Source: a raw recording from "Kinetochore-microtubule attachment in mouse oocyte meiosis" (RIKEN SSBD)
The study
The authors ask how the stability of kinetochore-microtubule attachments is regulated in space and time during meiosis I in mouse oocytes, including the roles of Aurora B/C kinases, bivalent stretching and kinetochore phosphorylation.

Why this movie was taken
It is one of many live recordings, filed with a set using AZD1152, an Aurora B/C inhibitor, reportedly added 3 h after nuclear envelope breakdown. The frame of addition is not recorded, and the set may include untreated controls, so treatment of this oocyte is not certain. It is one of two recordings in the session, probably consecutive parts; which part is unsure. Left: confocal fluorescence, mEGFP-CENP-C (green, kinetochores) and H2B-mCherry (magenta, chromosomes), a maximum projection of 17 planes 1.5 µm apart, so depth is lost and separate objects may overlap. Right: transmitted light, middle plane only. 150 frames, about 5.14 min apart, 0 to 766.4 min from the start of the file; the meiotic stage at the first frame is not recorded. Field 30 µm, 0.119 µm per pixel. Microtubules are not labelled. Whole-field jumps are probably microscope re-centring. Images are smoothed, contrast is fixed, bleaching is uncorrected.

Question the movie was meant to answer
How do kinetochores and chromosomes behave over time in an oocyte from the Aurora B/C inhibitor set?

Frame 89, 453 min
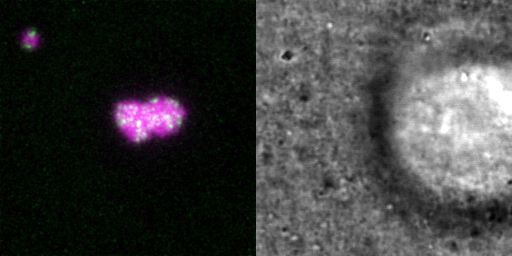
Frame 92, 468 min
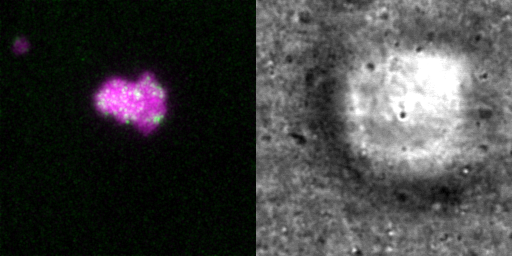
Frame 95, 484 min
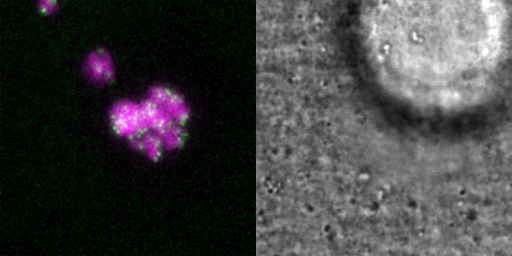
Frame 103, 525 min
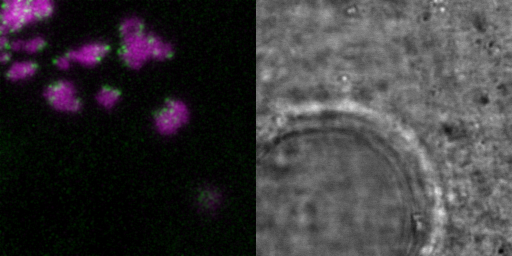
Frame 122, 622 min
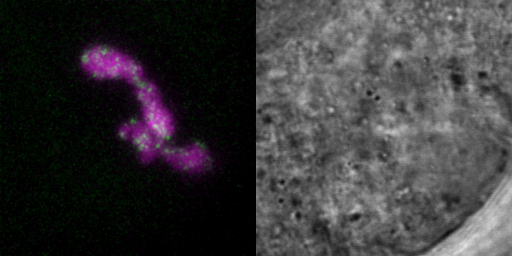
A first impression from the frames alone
After about 8 h without organised kinetochores, the mass peels apart from one side and kinetochores switch to its surface. Seen: from 370 to 453 min CENP-C dots lie all over one compact mass. From 468 to 499 min one lobe stays bright and compact with scattered CENP-C, while other lobes are dimmer and carry CENP-C along their rims. A smooth, granule-poor patch appears nearby. By 545 to 566 min most groups carry CENP-C at their edges. Inference: microtubules capable of pulling on kinetochores engage late and from one side, so intact and remodelled chromosomes coexist for about 30 min. Late switching of a whole chromosome set after clumping is not explained by the background; drug action, late entry or slow spindle assembly could all contribute. Overlap in depth could create part of the bright/dim contrast.

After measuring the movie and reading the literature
Clumped egg chromosomes come apart again around hour eight
In this one egg cell the chromosomes clump for about two hours and then come apart with their microtubule-attachment sites (kinetochores) nearer the surface; two sister cells also clump and reopen, one with the same surface shift and one without, so this is probably passage between the two meiotic divisions, though the division stage and microtubules could not be tested.

What could not be tested comes first. Tubulin is unlabelled, the movie is a maximum projection, the drug time and meiotic stage are unrecorded, and the 30 µm field often misses the cell edge. Any statement about microtubules, spindle, division or drug is inference.

The event itself is largely real in this one oocyte. Chromosomes gather from about 290 min, form one mass by about 340 min and open from about 470 min. Relative to a null that fills each body with kinetochores, CENP-C foci are deep in the clump (0 of 18 frames below null) and then nearer the rim (16 of 16 frames, 103-118), also among bodies of similar size. For 15-25 min a bright core with deep foci coexists with dimmer lobes whose foci lie near the edge. Foci in dim lobes are not dimmer, so defocus is not enough, but the lobes are thinner. Cytoplasm clears around the chromosomes in 8 of 9 frames at 94-102, against 3 of 18 before, and the clearing then fades (3 of 9).

Projection could have helped: in L4 a turning spindle alone moves the depth rank from 0.33 to 0.68. Two of the reader's points need correcting: separate bodies with paired foci were visible earlier, and 'from one side' is only a projected direction.

Sister movies make the event less exceptional. Clumping and reopening occur in both that reach the stage. L15 opens from one side with a bright core and dim fringe, and its kinetochores move to the rim. L4, after making a polar body, reopens with kinetochores facing inward, so the rim shift repeats in 1 of 2. In all three oocytes single CENP-C foci dim stepwise at clumping, in L19 about two hours before the peel. This fits sister kinetochores resolving at meiosis I exit.

The nearest paper opened, PMC6680117, times normal anaphase I and interkinesis at about 80 min before individualisation; PMC3937256 describes retracted polar bodies after Aurora inhibition. I favour an interkinesis-like clump followed by re-individualisation (about 60%).

Against me: no division was seen at gathering, the clump lasts about 130 min, the dimming is slower than in the sisters, foci do not double, body H2B does not halve, L15's clear zone does not vanish, and the only clear furrow, followed by a nucleus, comes later. Late spindle function within meiosis I keeps about 25%. The source text could not be read.

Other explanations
1. Very late spindle function within meiosis I, the reader's view (about 25%). FOR: bodies scatter in frames 20-56 without a plate; strong clearing only at 94-102; later furrow and nucleus; delayed bipolarisation is known after MPS1 inhibition (PMC12214816). AGAINST: a weak clear zone exists early (17 of 20 frames); foci dim stepwise about 2 h before the peel, as at exit in the sisters; L15 and L4 clump and reopen after an earlier spindle-like stage. Untested: tubulin.
2. Projection and body size (about 10%). FOR: L4 rank 0.33→0.68 on turning; thin bodies look dim. AGAINST: shape-null and size-matched results above, 16 of 16 frames. Untested: z-stack.
3. Mechanical effect of the round body, probably an injected oil droplet (about 5%). FOR: the clump overlaps its image in frames 82-94 and opens as it moves off. AGAINST: L15 opens without that overlap; does not explain rim kinetochores.

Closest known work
Nearest, opened at passages: PMC6680117, live normal mouse oocytes. Same: anaphase I, interkinesis, then prometaphase II defined by chromosome individualisation and congression. Differs: half the set after a polar body, shorter clump. What is left as new: only that one oocyte of uncertain treatment, with no division seen, shows a longer clump and a bright/dim, inside/rim mixture while opening.
PMC3937256 (opened at passages): ZM447439, AZD1152 or dominant-negative AURKC oocytes begin polar bodies, fail cytokinesis and retract them; high ZM447439 bypasses the checkpoint. Same kind as L15; no kinetochore-position time course in the passages read.
PMC4534787 (opened at passages): review; loss of Aurora-B and -C activity gives premature segregation, failed cytokinesis, polyploid oocytes.
PMC12214816 (opened at passages): MPS1 inhibition delays spindle bipolarisation; supports rival 1, different drug.
PMC7253481 (opened at passages): kinetochore-dependent bipolarisation in meiosis I, kinetochore-independent in meiosis II.
PMC8629431 (not opened, abstract only): sister kinetochore co-orientation is lost after meiosis I via separase.

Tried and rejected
Foci counting for sister splitting: 42-45 early, 53 late, inconclusive; a low threshold over-counted (86 at frame 7). Isolated bodies, bivalent versus dyad: CENP-C per body falls about 17,500-19,400 (frames 12-30) to 8,800-9,600 (100-116) but H2B only to about 26,000, few bodies, maximum projection: inconclusive. Bleaching as the cause of dimmer foci: unlikely, the fall is a step at clumping in 3 of 3 movies. Lobe dimness as defocus: rejected. H2B brightness as compaction: confounded by thickness. 'Clear zone absent in every clump': dropped, L15 gives 7 of 12 frames below 0.9 and L19 loses it again at 103-111. 'Rim shift is general': dropped, 1 of 2 sister movies. Ki-67 clustering search: no oocyte match.

